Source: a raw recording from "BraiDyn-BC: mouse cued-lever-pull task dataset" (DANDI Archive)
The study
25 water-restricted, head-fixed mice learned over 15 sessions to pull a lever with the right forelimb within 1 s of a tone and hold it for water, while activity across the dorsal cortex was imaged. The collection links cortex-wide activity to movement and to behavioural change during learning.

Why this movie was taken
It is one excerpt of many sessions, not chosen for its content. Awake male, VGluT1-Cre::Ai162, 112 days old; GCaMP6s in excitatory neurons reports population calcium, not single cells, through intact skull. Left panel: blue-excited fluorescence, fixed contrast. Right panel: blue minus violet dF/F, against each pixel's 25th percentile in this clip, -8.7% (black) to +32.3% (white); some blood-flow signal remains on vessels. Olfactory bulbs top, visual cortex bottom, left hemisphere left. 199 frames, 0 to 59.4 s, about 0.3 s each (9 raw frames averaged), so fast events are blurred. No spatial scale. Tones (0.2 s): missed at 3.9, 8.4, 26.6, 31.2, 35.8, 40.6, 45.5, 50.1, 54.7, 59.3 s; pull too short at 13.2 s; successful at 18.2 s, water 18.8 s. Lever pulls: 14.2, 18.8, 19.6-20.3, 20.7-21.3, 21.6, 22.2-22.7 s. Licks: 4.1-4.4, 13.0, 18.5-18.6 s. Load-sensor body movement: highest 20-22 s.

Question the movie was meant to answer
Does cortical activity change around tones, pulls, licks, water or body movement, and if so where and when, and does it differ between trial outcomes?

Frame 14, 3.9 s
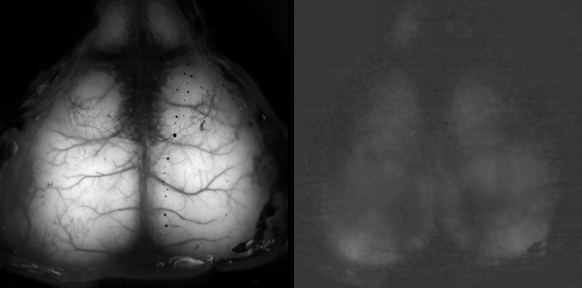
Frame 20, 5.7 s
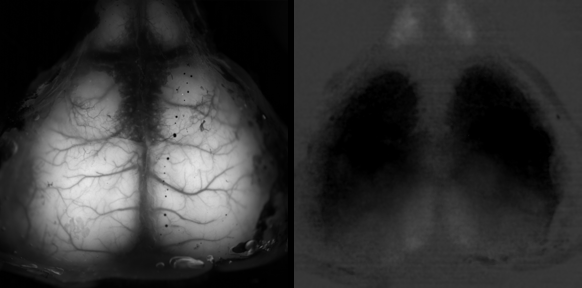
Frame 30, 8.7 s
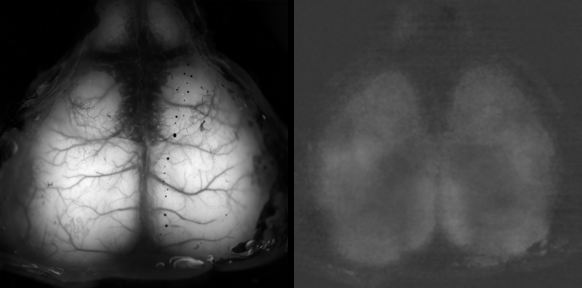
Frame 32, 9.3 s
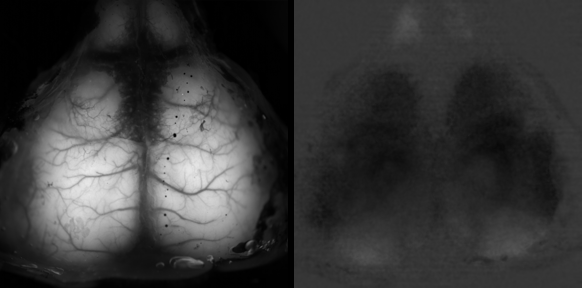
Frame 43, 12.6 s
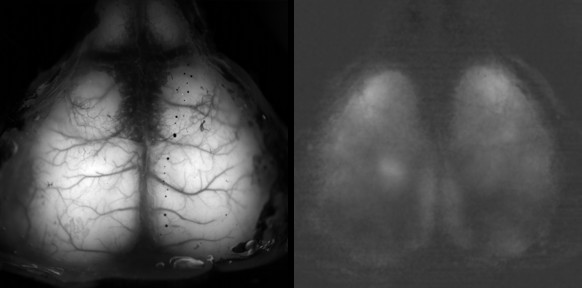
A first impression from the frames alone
After every tone the balance moves from anterior frontal to visual cortex, whatever the outcome. Seen (notes): across all 12 tones anterior frontal cortex falls and visual cortex rises on average, including nine missed trials without licks. The same tone sequence placed at other times gave no change as large. Established: sounds can evoke small movements and arousal that activate visual cortex. Inference: the tone, or an orienting twitch, may reset the cortical state even when the mouse does not act. Frontal cortex falls when a learned cue might be expected to recruit it, so at day 5 the tone may act more as an alerting stimulus than as a motor cue.

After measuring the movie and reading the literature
Ignored tones shift front-back cortical balance, one mouse
In one mouse filmed on three days, activity at the front of the brain dropped and activity at the back briefly rose after 19 of 20 tones that it did not answer; two other mice instead showed a frontal rise, and whether small unseen movements cause the change could not be tested.

Does a tone that the mouse ignores still change its cortex? In one mouse it does, nearly always. Why is untested, because the whisker, face and pupil records needed to find a small twitch were not available.

In the main clip the balance moved from anterior frontal to visual cortex after 10 of 11 testable tones and 8 of 9 misses. For misses the frontal fall (-5.4 points, p 0.035) and the balance (p 0.023) survive sliding the tone sequence through the clip; the visual rise alone does not (p 0.15). One miss shows no shift and one reverses, so "every tone" is too strong. One miss included licks.

Two more days of the same mouse strengthen it: 19 of 20 misses, matched by none of 5000 random shifts, and 16 of 17 misses without licks (p 0.0008). Tones often arrive when frontal activity is high, so it might have subsided anyway; but the frontal fall exceeded that at matched tone-free times in 19 of 20 misses, the visual rise in 14 of 20 (few control times, so approximate). Trials with pulls shift more, so only the direction is shared across outcomes.

Two other mice did not show it: frontal cortex rose in 15 of 17 tones. Most of those trials had pulls or licks, leaving one miss without a lick. On pull trials alone the mice still differ, but three mice cannot establish an individual trait.

The posterior rise is broad and brief; the frontal fall is slower. The likeliest cause is a small orienting or arousal response. The missed-tone map resembles this mouse's movement map (r 0.85-0.87), although arbitrary times resemble it too and day 3 is not significant. Sounds are known to evoke small movements that predict V1 activity, and pure tones trigger whisker twitches. Against this, five of six misses with a near-silent load sensor still shift, frontal activity on day 11 is unrelated to movement, and the frontal fall is no larger with pulls. The rival is that the tone ends a frontal waiting state, akin to the anticipatory motor-cortex rise in another task.

Processing is unlikely to make it: the fixed per-pixel baseline sets each clip's offset, not tone timing; it is present in blue fluorescence before violet subtraction, without image motion. Averaging to 0.3 s blurs onsets, late haemodynamics are not excluded, and each clip is one minute of about thirty.

The claim that the cue lacked motor meaning at day 5 has no support. The source paper shows pull-aligned activity; I found no tone-aligned or missed-trial analysis in the passages read. What remains new is a frontal fall to an unanswered tone, in one mouse.

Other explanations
1. The tone ends a frontal hold/expectation state (about 30%, may coexist). For: climb before tones, then a drop beyond matched controls in 19/20; frontal fall slower than the posterior rise, independent of pulling, present with little movement. Against: frontal rises after tones in two other mice; frontal also falls without tones (day-11 clip); 3 of 20 tones come at below-median frontal level; with 3-4 s intervals, a ramp cannot be told from recovery after the last dip; no untoned or probe interval tests expectation.
2. Phase coincidence or regression to the mean with tones about 4.6 s apart (about 7% as sole cause). For: tones land on high frontal values; single-clip results depend on the window. Against: shift nulls, matched controls, repeats on two days.
3. Blood flow or optics (about 3%): onset within 0.6 s, present in blue, no image motion. The violet channel was not available separately, so late frontal negativity could be partly haemodynamic.
4. Direct auditory drive of visual cortex: the posterior rise is broad, and published V1 responses follow movement; not excluded, and not separately tested.
5. Cue has lost, or not yet gained, motor meaning at day 5 (first reader): no support; days 3 and 11 look alike. Days 1 and 15 are not available.

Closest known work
Nearest: PMC9905016 (Bimbard 2023, opened): sounds evoke stereotyped small movements and arousal that predict V1 activity; same posterior rise; differs: Neuropixels, no frontal decrease in the passages read. Left as new: a frontal fall to an unanswered task tone, in one mouse.
PMC13326863 (Zimmer-Harwood 2026, opened): 200 ms pure tones, down to 50 dB, trigger whisker twitches with whole-body twitch and pupil dilation; makes an unseen twitch at 70 dB plausible; differs: auditory cortex.
PMC8285666 (Esmaeili 2021, opened): a trained cue transiently suppresses orofacial sensorimotor cortex in wide-field imaging, so cue-evoked motor suppression is known; differs: whisker cue, withholding task, learning-dependent.
PMC8186564 (Orsolic 2021, opened): trained mice show a MOp/MOs decrease with reduced movement, then an anticipatory rise before stimulus onset; resembles the pre-tone climb; differs: visual task, no tone.
PMC5883328 (Shimaoka 2018, opened): arousal effects differ in sign between areas; anterior frontal cortex not among its regions.
PMC7758730 (Jacobs 2020, opened): global low-frequency power differs between choice and miss trials; not a tone-locked switch.
PMC13738511 (2026 preprint; only about 2,000 characters available): phase of a resting brain-wide rotational mode when a cue arrives predicts pulling; anatomy and dataset could not be checked.
PMC12871110 (opened): spontaneous forepaw movement motifs, Shank3 mice; no cue.
PMC12307678: source, see above.

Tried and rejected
Duplicate frames, clipping, image shift: clean. Motion energy of tissue beside the brain as a twitch detector: did not follow the load sensor (r -0.15, -0.64, -0.15), so it fails its positive control and says nothing about twitching. "After every tone": rejected (exceptions at 26.6 and 54.7 s). Outcome-independent size: rejected. Visual rise in misses of the main clip alone: not significant. Visual specificity: rejected, the rise is broad. Sustained visual rise: rejected. Frontal fall in other mice: not seen, but outcome-confounded. My first draft said tones usually land at the 71st-95th percentile of frontal activity; in the main clip that is 6/9, and three lie at 0.34-0.63. Movement regression: could not be run. Literature searches found no direct match for a tone-evoked frontal decrease on missed trials.

